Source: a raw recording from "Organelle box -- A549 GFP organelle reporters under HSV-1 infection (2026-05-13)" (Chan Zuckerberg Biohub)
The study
Live human lung adenocarcinoma A549 cells, each well carrying one GFP-tagged organelle marker, were left uninfected or infected with mCherry-tagged herpes simplex virus 1 (HSV-1) at MOI 3 and imaged on a spinning-disk confocal every 3 h. The collection allows organelles to be compared with and without infection.

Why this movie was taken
It is one of 9 uninfected control fields (well D3) for the COG8 marker; 15 infected fields come from well C3. Fields of a well may overlap and are not independent replicates. The movie was not chosen for what it shows. Four panels show one field: top left, GFP-COG8 (Golgi apparatus), a maximum projection that may not span the whole cell depth; top right, label-free phase, one plane; bottom left, the viral mCherry channel, one plane, with no virus added here; bottom right, Hoechst (DNA), one plane. There are 8 frames, at 0, 3, 6, 9, 12, 15, 18 and 21 h after virus was added to the infected wells; 0.352 µm per pixel. Contrast is fixed, with gamma 0.7 for fluorescence; the brightest parts may saturate. Bleaching, drift and focus are uncorrected. Cells can move, divide or detach unseen between frames.

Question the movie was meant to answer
Without virus, how do the COG8 signal, the cells and their nuclei look over 21 h, and does anything change?

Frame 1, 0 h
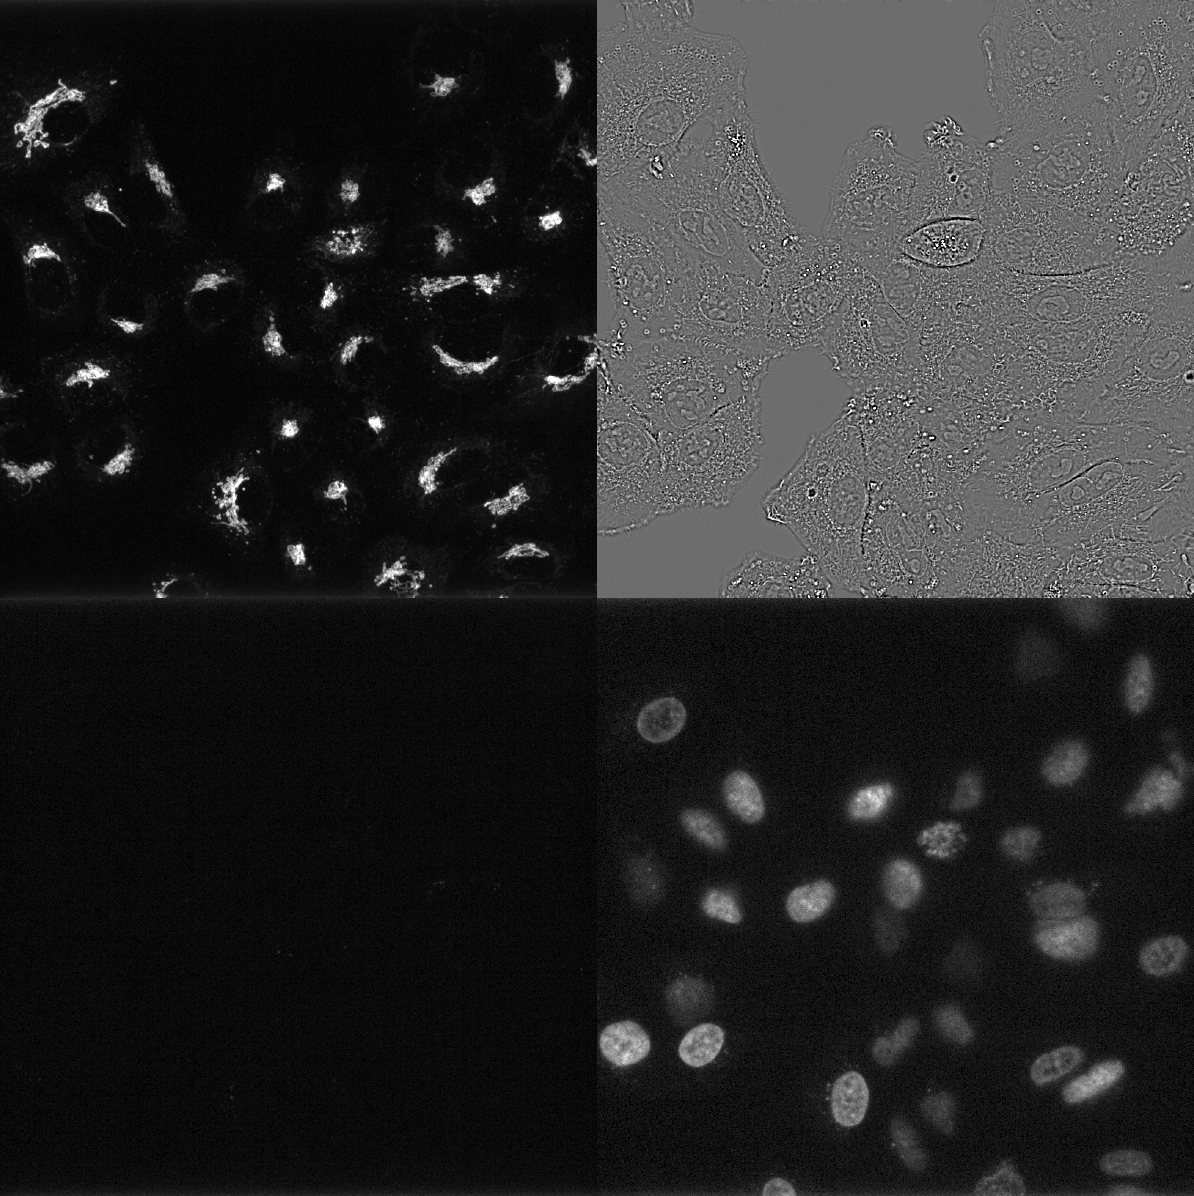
These A549 epithelial cells carry GFP on COG8, a subunit of the conserved oligomeric Golgi complex. From other work, COG tethers vesicles that return glycosylation enzymes to earlier cisternae, and COG8 belongs to lobe B, much of which rides on vesicles while lobe A stays Golgi-bound [PMC6771879]. Its signal therefore reports both where the Golgi is and whether the tether stays with it. In interphase, dynein gathers Golgi stacks along microtubules near the centrosome, where they link into a ribbon. HSV-1 is known to disrupt the Golgi, so this uninfected field shows how much the organelle changes through growth, movement and division alone.

The culture looks healthy. Cells form a flat, spread sheet with open gaps, about a sixth of the field, that they could still grow into, and the viral mCherry channel is essentially empty, as expected. Nearly every cell holds COG8 in one juxtanuclear Golgi, from compact knots to long ribbons curving around the nucleus, with only faint signal elsewhere. One cell in the upper middle of the sheet stands apart: it is contracted into a refractile spindle packed with dense granules, its Hoechst signal is clumped, and its COG8 lies in coarse spots still gathered at the nucleus. It could be entering mitosis, but the granules cover the same area, so dye held in cytoplasmic granules over an interphase nucleus, or a stressed cell, would look alike. The other nuclei are mostly smooth ovals; their differing Hoechst brightness probably reflects focal depth and dye uptake as well as DNA content.

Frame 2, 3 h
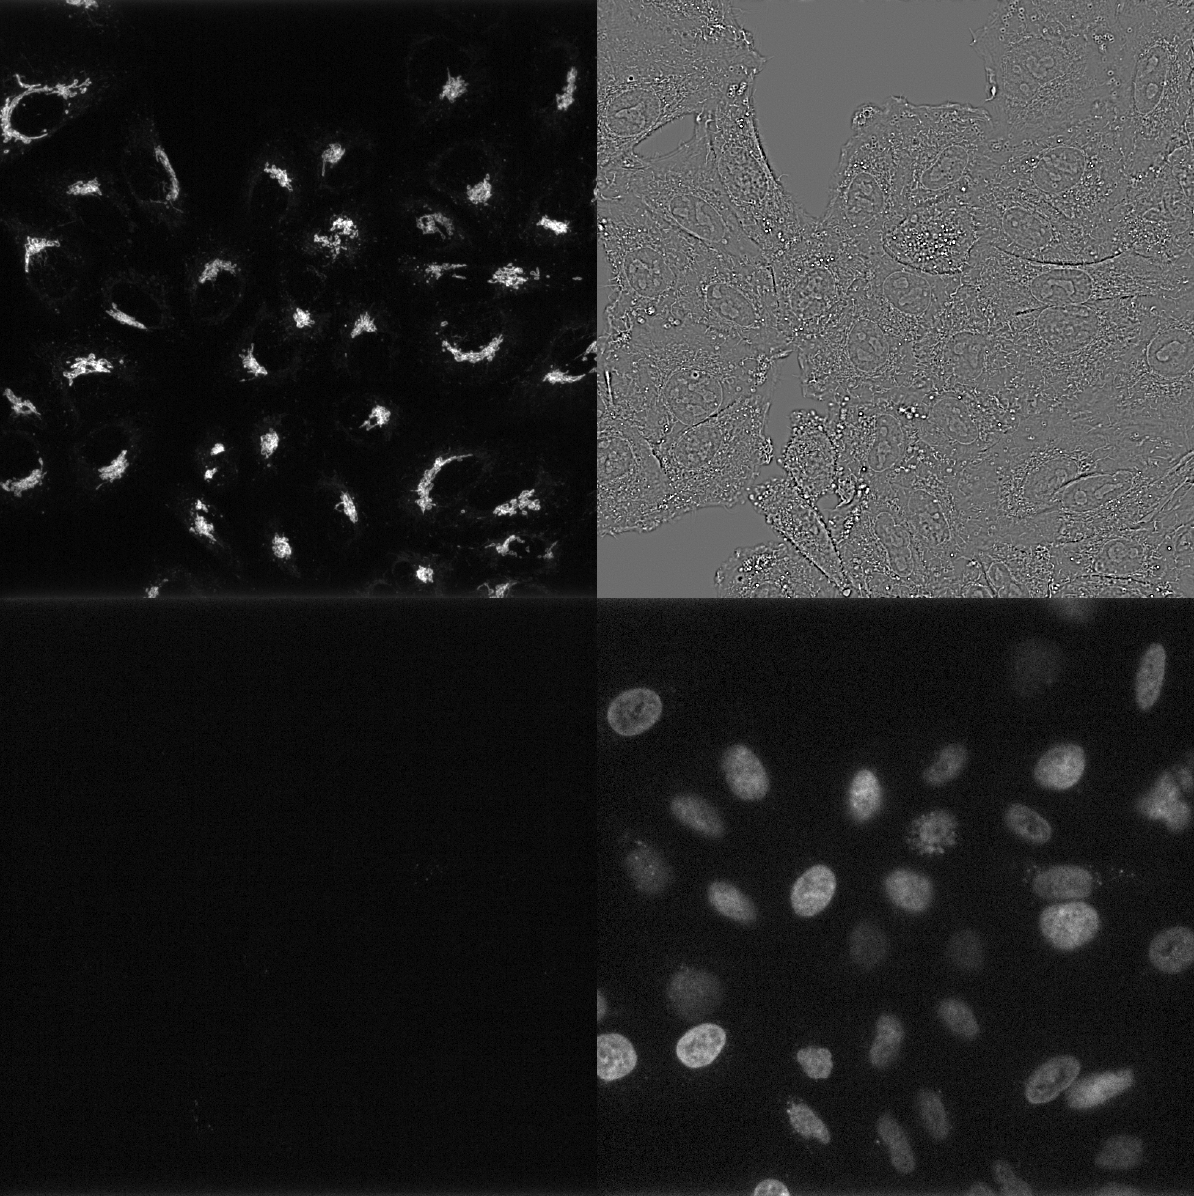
The sheet keeps growing and remodelling while its Golgi stay assembled. Beside the central gap, a large cell with one oval nucleus and a loosely scattered COG8 ribbon has probably divided: two smaller nuclei now lie there in two small, granular cells. Mitosis itself fell between frames. Each has COG8 back in bright juxtanuclear patches, one still as two separate knots, consistent with daughters regathering Golgi stacks that are not yet fully joined.

The contracted, granular cell is spreading back into the sheet. Its refractile outline has relaxed, its Hoechst granules now surround a dimmer centre, and its COG8 has gathered into a few larger clusters. Prophase should not last 3 h, so an interphase cell with dye-holding granules fits better than one about to divide, although mitotic exit without division or early death remains possible.

Elsewhere, ribbons bend and lengthen as cells move, one now curling around most of its nucleus, but COG8 stays on them. Cells have also advanced into the gaps, cutting the open area from about 16% to 11% of the field. The viral channel remains essentially empty.

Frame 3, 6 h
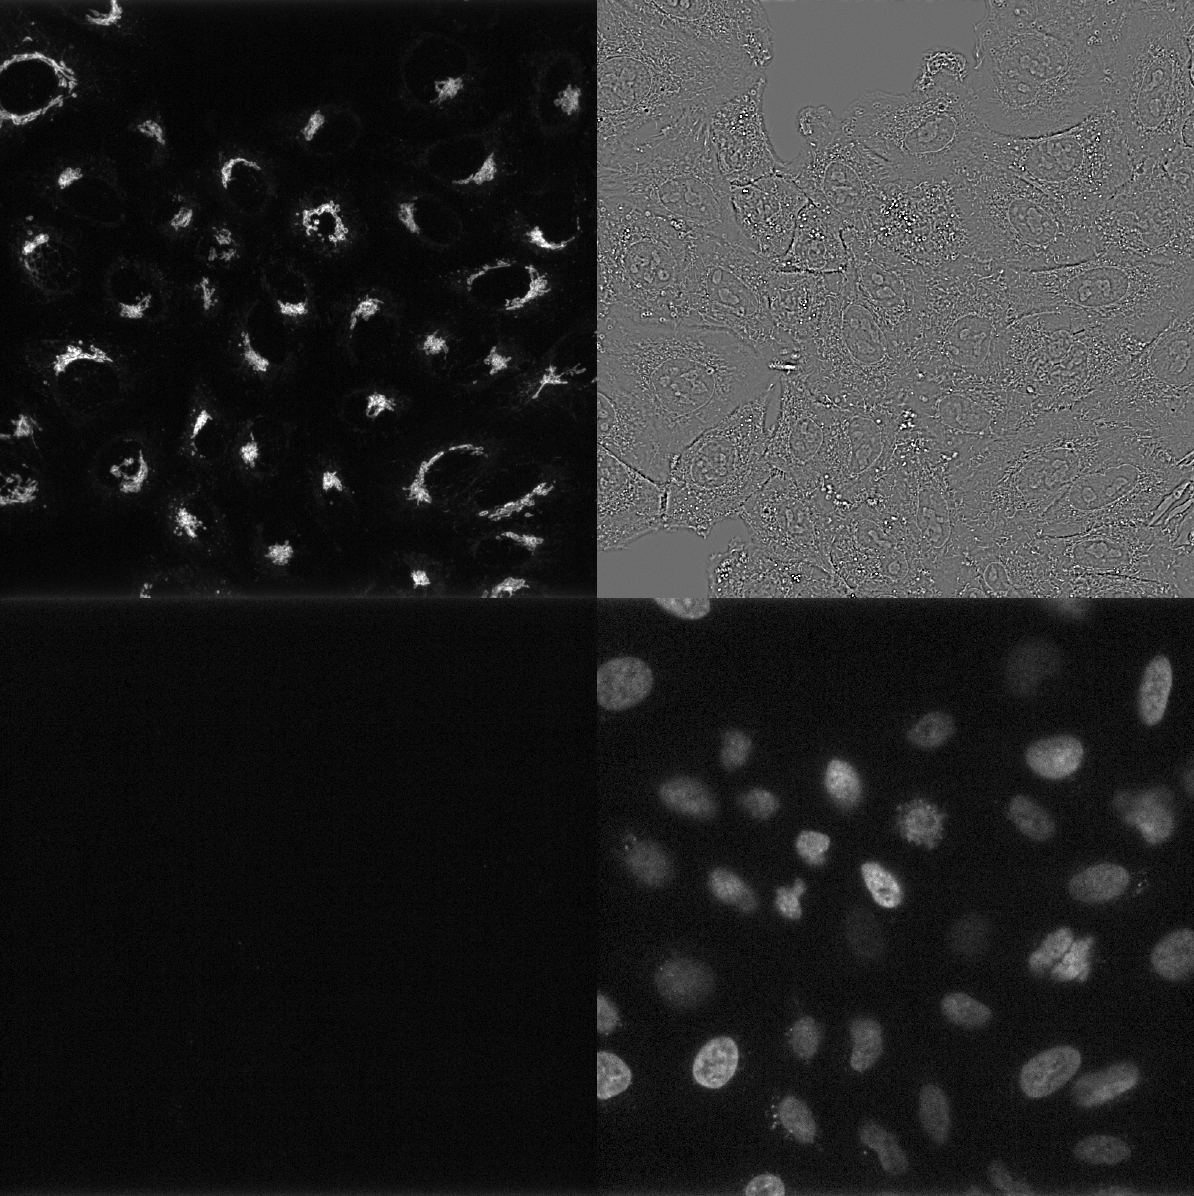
Division is the main change: three nuclei have probably each given rise to two between frames. Left of centre, two large nuclei are gone and two pairs of small ones lie in their places, the lower pair still irregular as in recently reformed nuclei. Toward the right, two lobed nuclei press together with a separate COG8 cluster on each outer side, which suggests two daughters, though a binucleate cell is possible. COG8 is already juxtanuclear in the daughters. In the lower pair, one has a single elongated patch while its sister holds several dimmer, separate clumps, probably because its Golgi stacks are still regathering.

The earlier daughters support that sequence: their nuclei are rounder, the two knots have become one Golgi, and the cells are spreading as the central gap narrows to a slit.

The granular cell has now flattened fully. A filled nuclear body shows beneath a ragged rim of Hoechst granules, and its COG8 forms a bright ring. An intact nucleus with an assembled Golgi points to interphase, but its earlier state is not shown. The viral channel stays empty.

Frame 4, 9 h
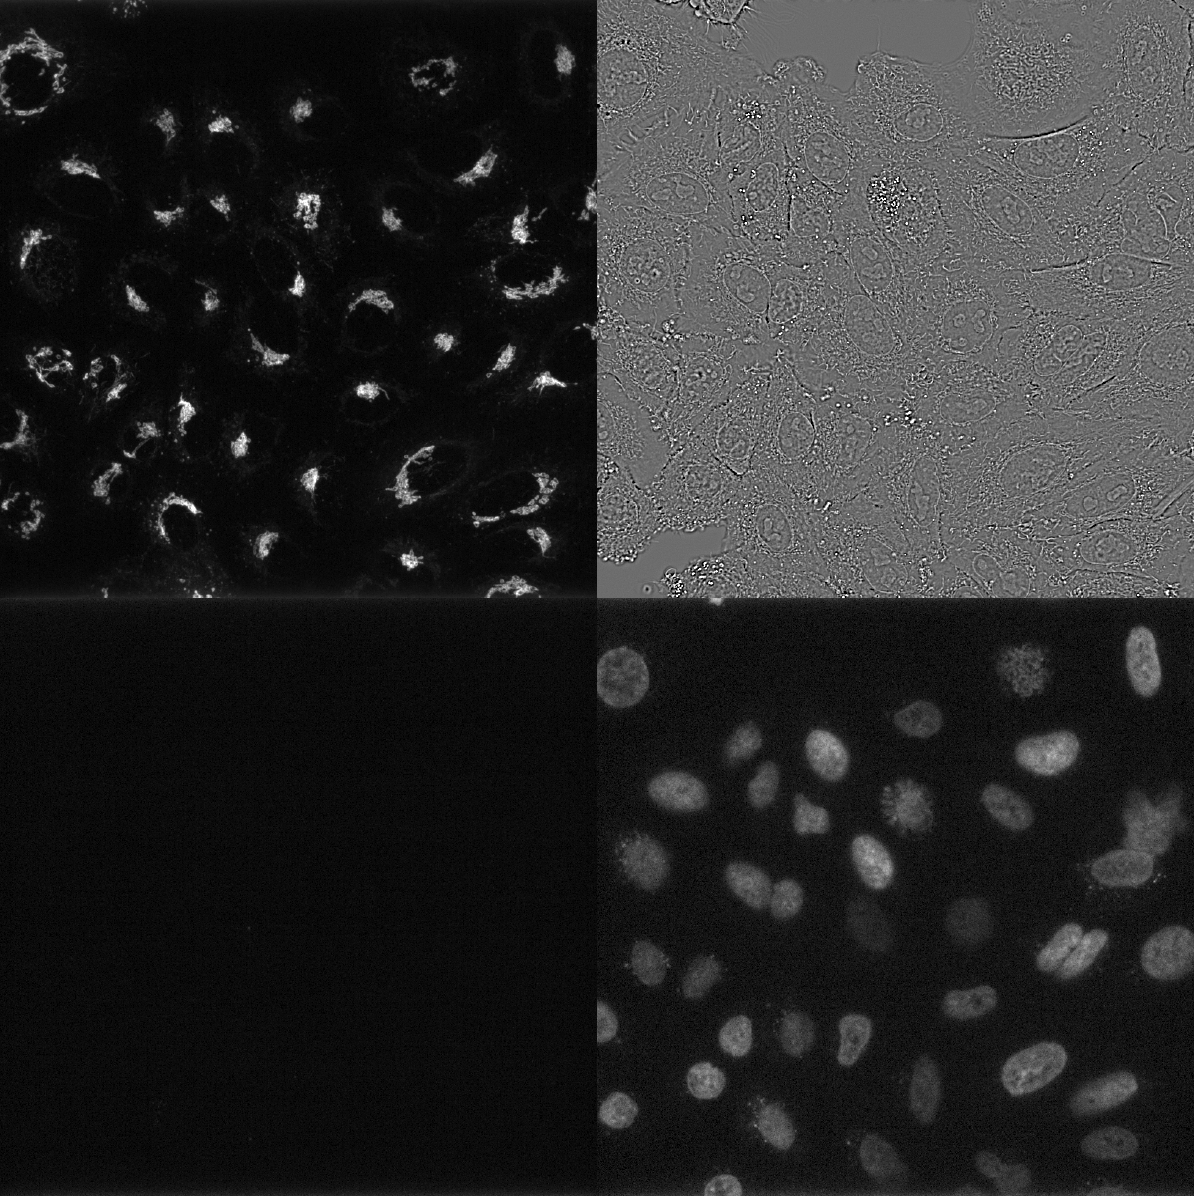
Two more cells on the left have probably divided between frames. One large nucleus near the left edge and a brighter one below it have each given way to two small nuclei. Each daughter already carries its own COG8, still looped and loose in the upper pair, as expected while stacks relink.

The earlier lower pair shows the next step: the separate clumps are now a compact juxtanuclear Golgi, though one nucleus remains irregular. The two pressed nuclei have smoothed, each with a COG8 cluster on its outer side, favouring daughters without excluding a binucleate cell.

The large cell beside the upper gap has entered a different state. Its smooth nucleus is now full of fine clumps, its nucleoli have gone in phase, where the whole nucleus has become coarsely textured, and its compact Golgi has opened into a broken ring. Together these suggest prophase. The granular cell differs: its texture lies mainly in the cytoplasm beside the nucleus, and its COG8 ring has drawn into a compact patch. The central slit has closed, and the viral channel stays empty.

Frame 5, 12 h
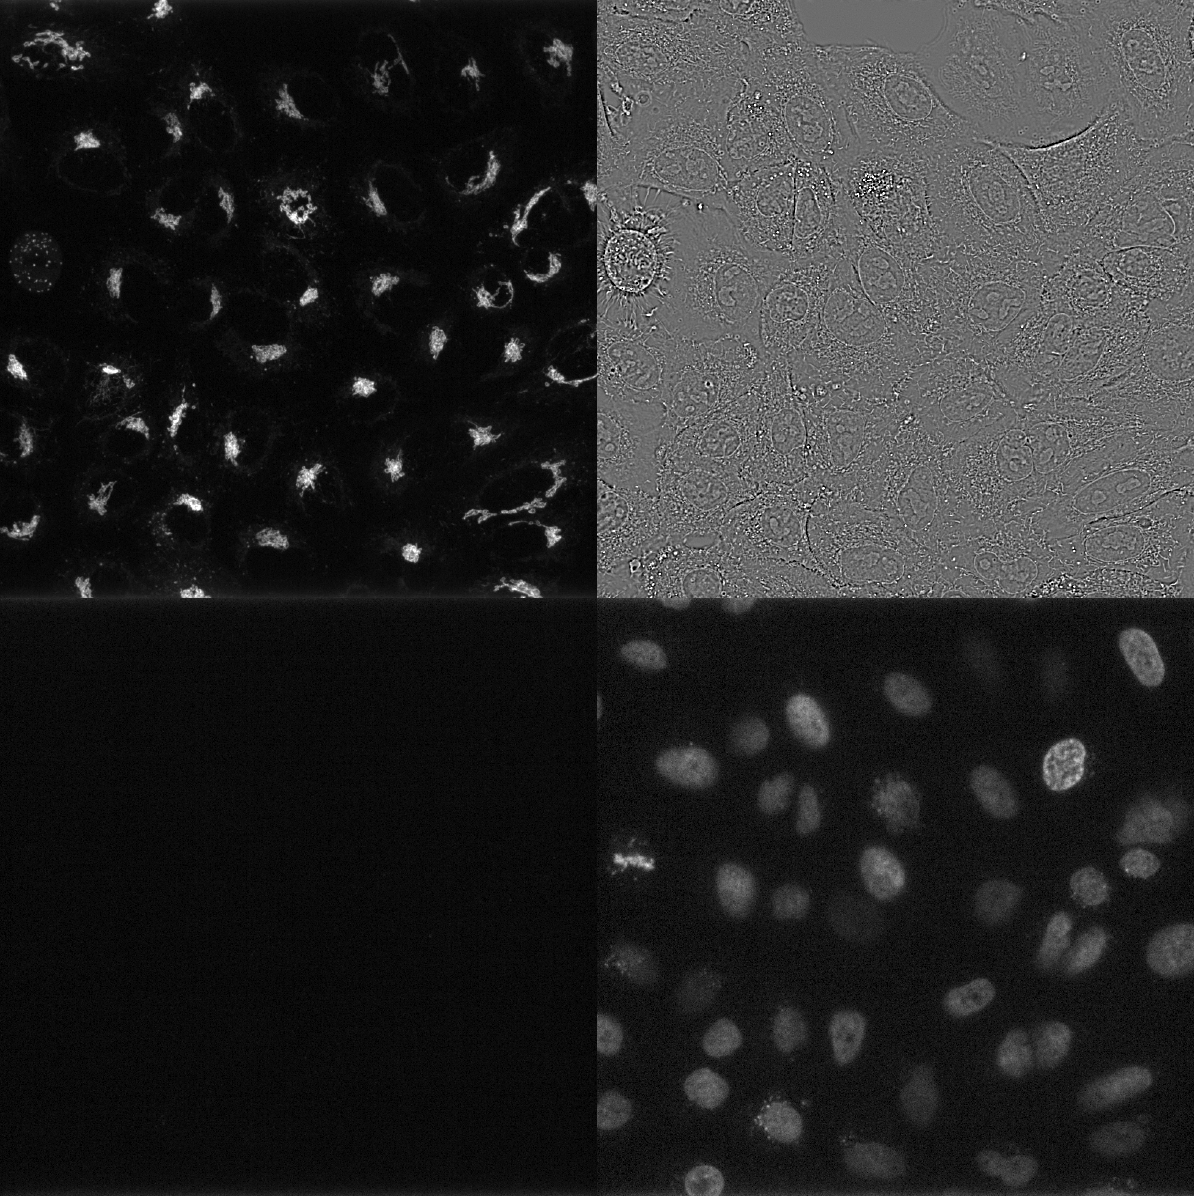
One left-hand cell is now caught in metaphase: it has rounded up on retraction fibres, its chromosomes form a bar seen edge-on, and its former COG8 ribbon is scattered as small spots through the cell. From other work, mitotic kinases unlink and vesiculate Golgi stacks, so this loss is a normal, temporary dispersal. Hoechst specks lie off the chromosome bar, in the cytoplasm; similar specks sat beside its nucleus before, so they are not condensed chromosomes.

At least three other cells have probably divided between frames. The granular nucleus beside the upper gap has become two dim nuclei in adjoining cells, each with its own COG8, confirming prophase. On the right, one oval nucleus gave way to two small ones, and below them a large nucleus with a long ribbon became two, each with a juxtanuclear Golgi. At the upper-left edge, the large nucleus inside an opened COG8 ring has been replaced by one about a third its area with a smaller, broken ribbon, so it may have divided too, with its sister at or beyond the edge. The once-pressed pair has moved apart, strengthening the daughter reading.

The already bright nucleus at upper right has become coarsely textured while its ribbon persists, possibly early prophase. The granular cell's nucleus remains undivided, and its COG8 has reopened into a ring. The viral channel stays empty.

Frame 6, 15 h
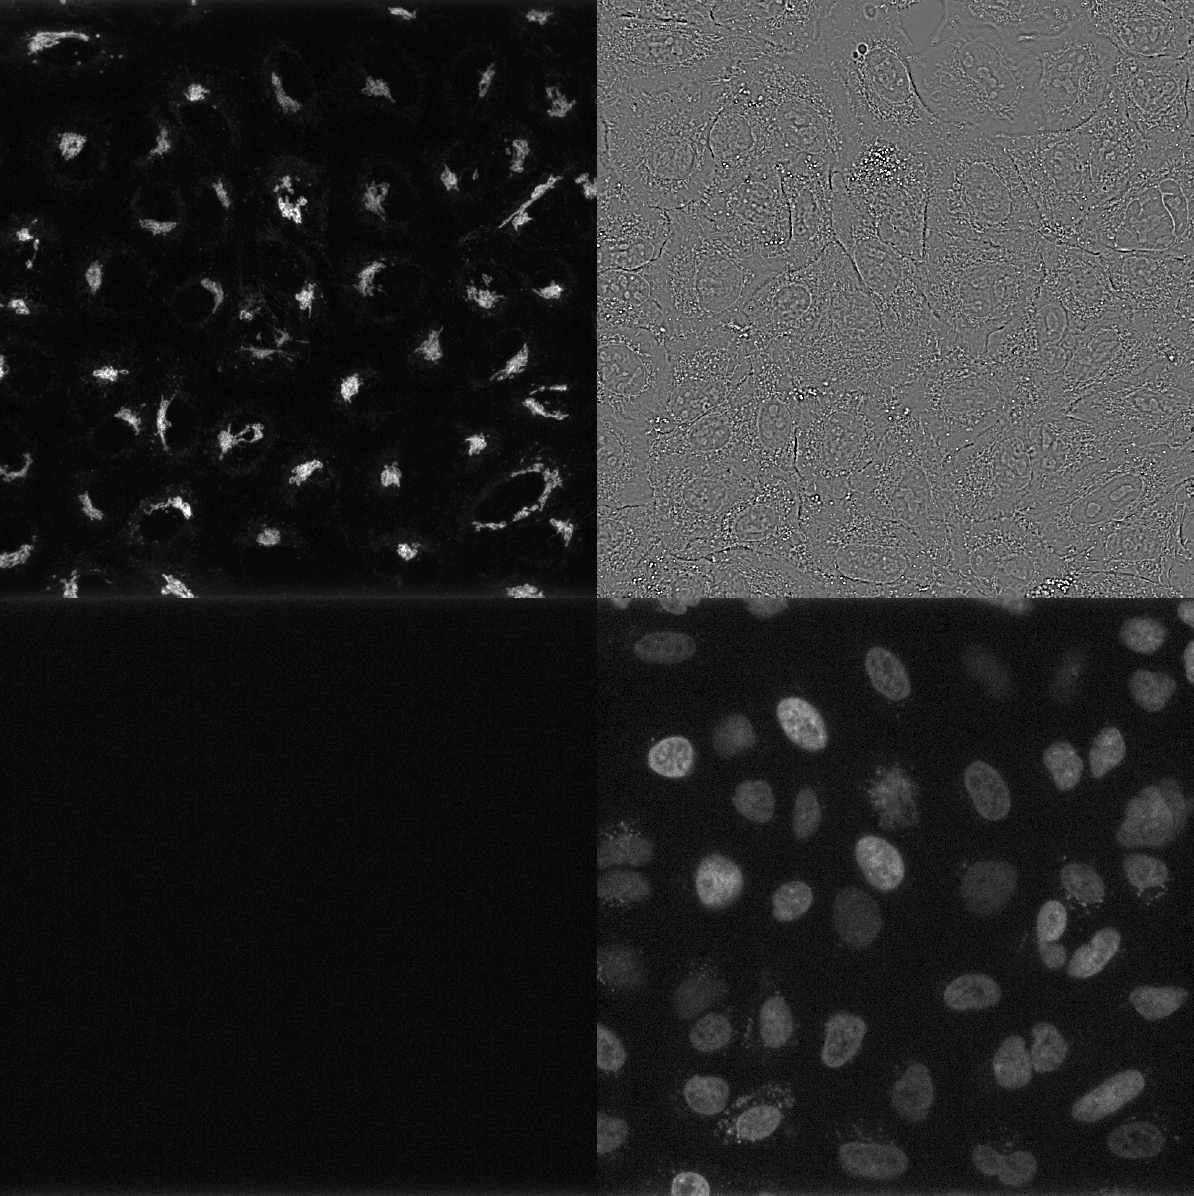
The left-hand metaphase cell has completed division, showing how fast the Golgi recovers: within 3 h its chromosome bar has become two nuclei, the cell has flattened back into the sheet, and scattered COG8 spots have regathered into a juxtanuclear patch beside each nucleus, one still trailing fragments. The tether was dispersed, not lost, and probably returned as Golgi membranes fused again and moved along microtubules.

The condensed upper-right nucleus has also become two, each with its own COG8, supporting the early-prophase reading. Above it, a large oval nucleus has probably divided between frames into two.

On the upper left, a nucleus has become smaller, brighter and coarsely textured while its COG8 remains compact, possibly approaching mitosis. By contrast, COG8 in a central cell has loosened into thin strands around a nucleus that is still smooth in Hoechst, although its outline and nucleoli have grown faint in phase. This could be G2 unlinking or the very start of prophase, or simply ribbon movement. The granular cell's nucleus remains undivided, its COG8 again irregular patches. Cells have nearly closed the upper gap, and the viral channel stays empty.

